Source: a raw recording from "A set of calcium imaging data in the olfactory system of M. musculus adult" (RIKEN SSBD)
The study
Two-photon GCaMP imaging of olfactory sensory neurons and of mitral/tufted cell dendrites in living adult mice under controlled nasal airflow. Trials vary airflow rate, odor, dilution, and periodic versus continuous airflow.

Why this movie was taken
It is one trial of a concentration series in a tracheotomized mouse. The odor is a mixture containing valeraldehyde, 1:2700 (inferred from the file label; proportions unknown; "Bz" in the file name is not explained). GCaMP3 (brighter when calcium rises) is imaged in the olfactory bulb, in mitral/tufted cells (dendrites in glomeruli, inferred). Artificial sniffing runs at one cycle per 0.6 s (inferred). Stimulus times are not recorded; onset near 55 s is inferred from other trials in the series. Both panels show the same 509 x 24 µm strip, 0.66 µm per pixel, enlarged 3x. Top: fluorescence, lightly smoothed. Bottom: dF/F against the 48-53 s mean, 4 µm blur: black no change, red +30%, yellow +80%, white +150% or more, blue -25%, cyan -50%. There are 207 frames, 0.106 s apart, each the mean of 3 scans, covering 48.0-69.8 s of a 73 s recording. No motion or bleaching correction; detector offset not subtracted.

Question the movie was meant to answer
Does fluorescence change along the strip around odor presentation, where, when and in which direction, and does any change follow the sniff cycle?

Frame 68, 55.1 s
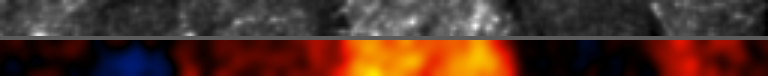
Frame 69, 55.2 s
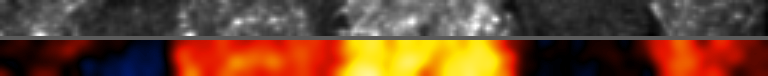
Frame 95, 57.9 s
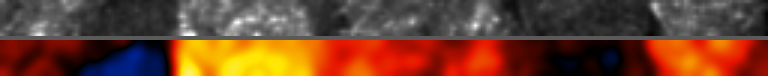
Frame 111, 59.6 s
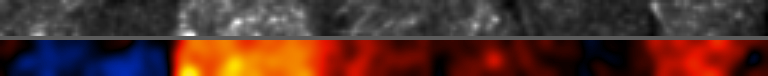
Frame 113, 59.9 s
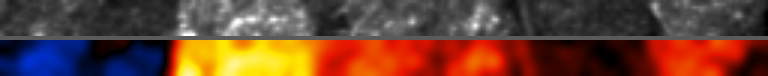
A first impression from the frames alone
Peak timing in the pump cycle advances during odor and returns in the after-excitation. Measured in the notes: peaks in this glomerulus fall about 0.15 s earlier in the 0.6 s cycle during odor than before it, then about 0.12 s later again in the late phase, close to the pre-odor position. Amplitude alone does not explain this, because the late peaks (up to 69%) are larger than many odor peaks (35-60%) yet hold the old phase. Inference: the odor volley and the late volley may be different inputs, one chemosensory and one airflow-driven with raised gain. If so, the same tuft shows two drives separable by phase. The alternative is that a falling residual concentration delays a weak odor volley.

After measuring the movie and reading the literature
Odor shifts a glomerulus's rhythm earlier, then back
In one patch of a mouse's smell center, the pulse of activity that follows each artificial sniff came about 0.15 s earlier in all nine odor cycles measured, and when a second burst followed the odor all eleven of its pulses were back near the no-odor timing, although they were as large as the odor pulses.

The tests that would decide the cause could not be run: there is no pump record, no other dilution and no continuous-airflow trial. What follows is one glomerulus of six, in one trial.

This glomerulus already pulses weakly with the artificial sniffs before odor. Two neighbors keep one continuous 0.599 s rhythm from before odor to long after it, so the sniff clock was not lastingly reset. Against that clock, peaks are early in 9 of 9 odor cycles and in 0 of 11 cycles before odor and 0 of 11 in the second excitation afterwards. Mean positions are 0.212, 0.059 and 0.195 s for pre, odor and late. Rise, peak and trough move together, so the volley comes sooner rather than being only cut short. Size does not set the timing: at similar brightness and modulation, odor and late peaks fall at 0.054 and 0.189 s, while pre and late volleys differ 3.6-fold in size and nearly agree in timing. Baseline decay, display choices, saturation and three-scan averaging do not produce it. The observation is confirmed, with larger dF/F values than first reported.

The account I favor is that odor adds an earlier, stronger input that dominates a weak airflow rhythm; when odor stops the glomerulus dips, then answers airflow with raised gain. That the volleys have different timing is seen. That one is chemical and the other mechanical is inferred.

Some measurements go against it. The late timing is 0.013-0.017 s earlier than before odor, more than the fit error. The first late cycles are intermediate (0.162-0.190 s), and late phase varies slightly with amplitude; both fit a trace of remaining odor. A second glomerulus also gains a larger late rhythm but does not return to its own phase. Against residual odor, timing does not keep slipping later, other odor-driven glomeruli are silent, and the late excitation grows from a dip. Stronger drive in the same afferents remains possible, since calcium amplitude is not input strength. A valve effect limited to the odor period is unlikely, because glomeruli shift by different amounts and directions, but it is not closed.

Odor-evoked phase advance is known in mitral cells (PMC7378796), and airflow alone drives bulbar output in rat (PMC3027679). The probable source, Iwata et al. 2017, is cited in papers I read but was not readable; its title suggests that odor phase coding is its theme. What may be extra is the return to near the airflow phase in an enlarged post-odor volley. Continuous airflow and other dilutions, against the pump record, would decide: airflow gain predicts that the late rhythm vanishes under continuous flow and that its phase ignores dilution.

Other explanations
1) Same afferents, stronger onset drive fires cells earlier during odor (about 20%). For: mitral cells advance spikes with stronger odor responses (PMC7378796). Against: late modulation is as large or larger yet keeps the late phase. Calcium amplitude is not input strength, so not excluded.
2) Falling residual odor, delayed as it weakens (about 20%). For: D responds first and may be most sensitive; windows at 62.4-63.6 s are intermediate (0.162-0.190 s); the late phase stays slightly earlier than pre. Against: after 65 s phase does not keep slipping later (0.210 s at 65.4, 0.182 s at 69.0); C and G are off; D rises from below baseline. Needs other dilutions; could not be run.
3) Inhibition truncating each odor volley (under 10% as sole cause). Against: the upward crossing advances as much as the peak. Inhibition may still set the phase, as E's phase changes suggest.
4) Pump or valve timing change during odor only (about 5%). Against: odor-pre shifts are D -0.149, G -0.051, C -0.027, B -0.014, E +0.116 s, not common. For: no pump record; B is a weak clock in odor (modulation 0.030, possible bleed from C), so a changed flow waveform is not excluded.
5) Indicator kinetics (about 2%): single-exponential lags for tau 0.1-1 s span only 0.077-0.141 s; brightness-matched epochs differ anyway.
6) Motion, bleaching, averaging: phases differ by glomerulus with sharp borders; bleaching does not reverse; simulated averaging gives at most 0.007 s.

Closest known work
Nearest opened: PMC7378796 (passages). Same - baseline sniff-locking and odor-evoked phase advance in putative mitral cells (268.6 to 206.7 ms), not in tufted cells; it cites Fukunaga 2012 and Igarashi 2012 for this. Differs - single-cell spikes, shift about 60 ms, graded with rate; no post-odor epoch in passages read. Left as possibly new: the return to near the pre-odor phase in a larger post-odor volley.
PMC3027679 (passages opened): same - airflow alone drives respiration-locked M/T firing under controlled nasal flow. Differs - rat electrophysiology; no return of phase in passages read.
PMC3578271 (passages opened): odor OFF responses in juxtaglomerular neurons. Differs - no sniff phase in passages read.
PMC8059884 (passages opened): inhalation-linked glutamate onto M/T cells with diverse dynamics. Differs - no airflow-phase comparison found.
PMC3610170 (passages opened): sniff-locked M/T glomerular calcium; offset effects tied to sniff bursts. Differs - natural breathing, no phase switch in passages read.
Iwata et al. 2017 (no PMC copy found, not opened): by title the closest of all.

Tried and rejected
A period of 0.61 s gave drifting phases in A and B; rejected for 0.5987 s. A's odor-phase reversal (+0.178 s) was not interpreted: small modulation on a steep baseline. B as a pump clock during odor is only weak support (modulation 0.030, phase close to C). Decaying baseline, gamma, clipping, indicator lag and three-scan averaging were tested as causes and rejected. E was tested as a second example and does not qualify: larger late rhythm, but phase 0.076 s off its pre value. A sister trial could not be opened.

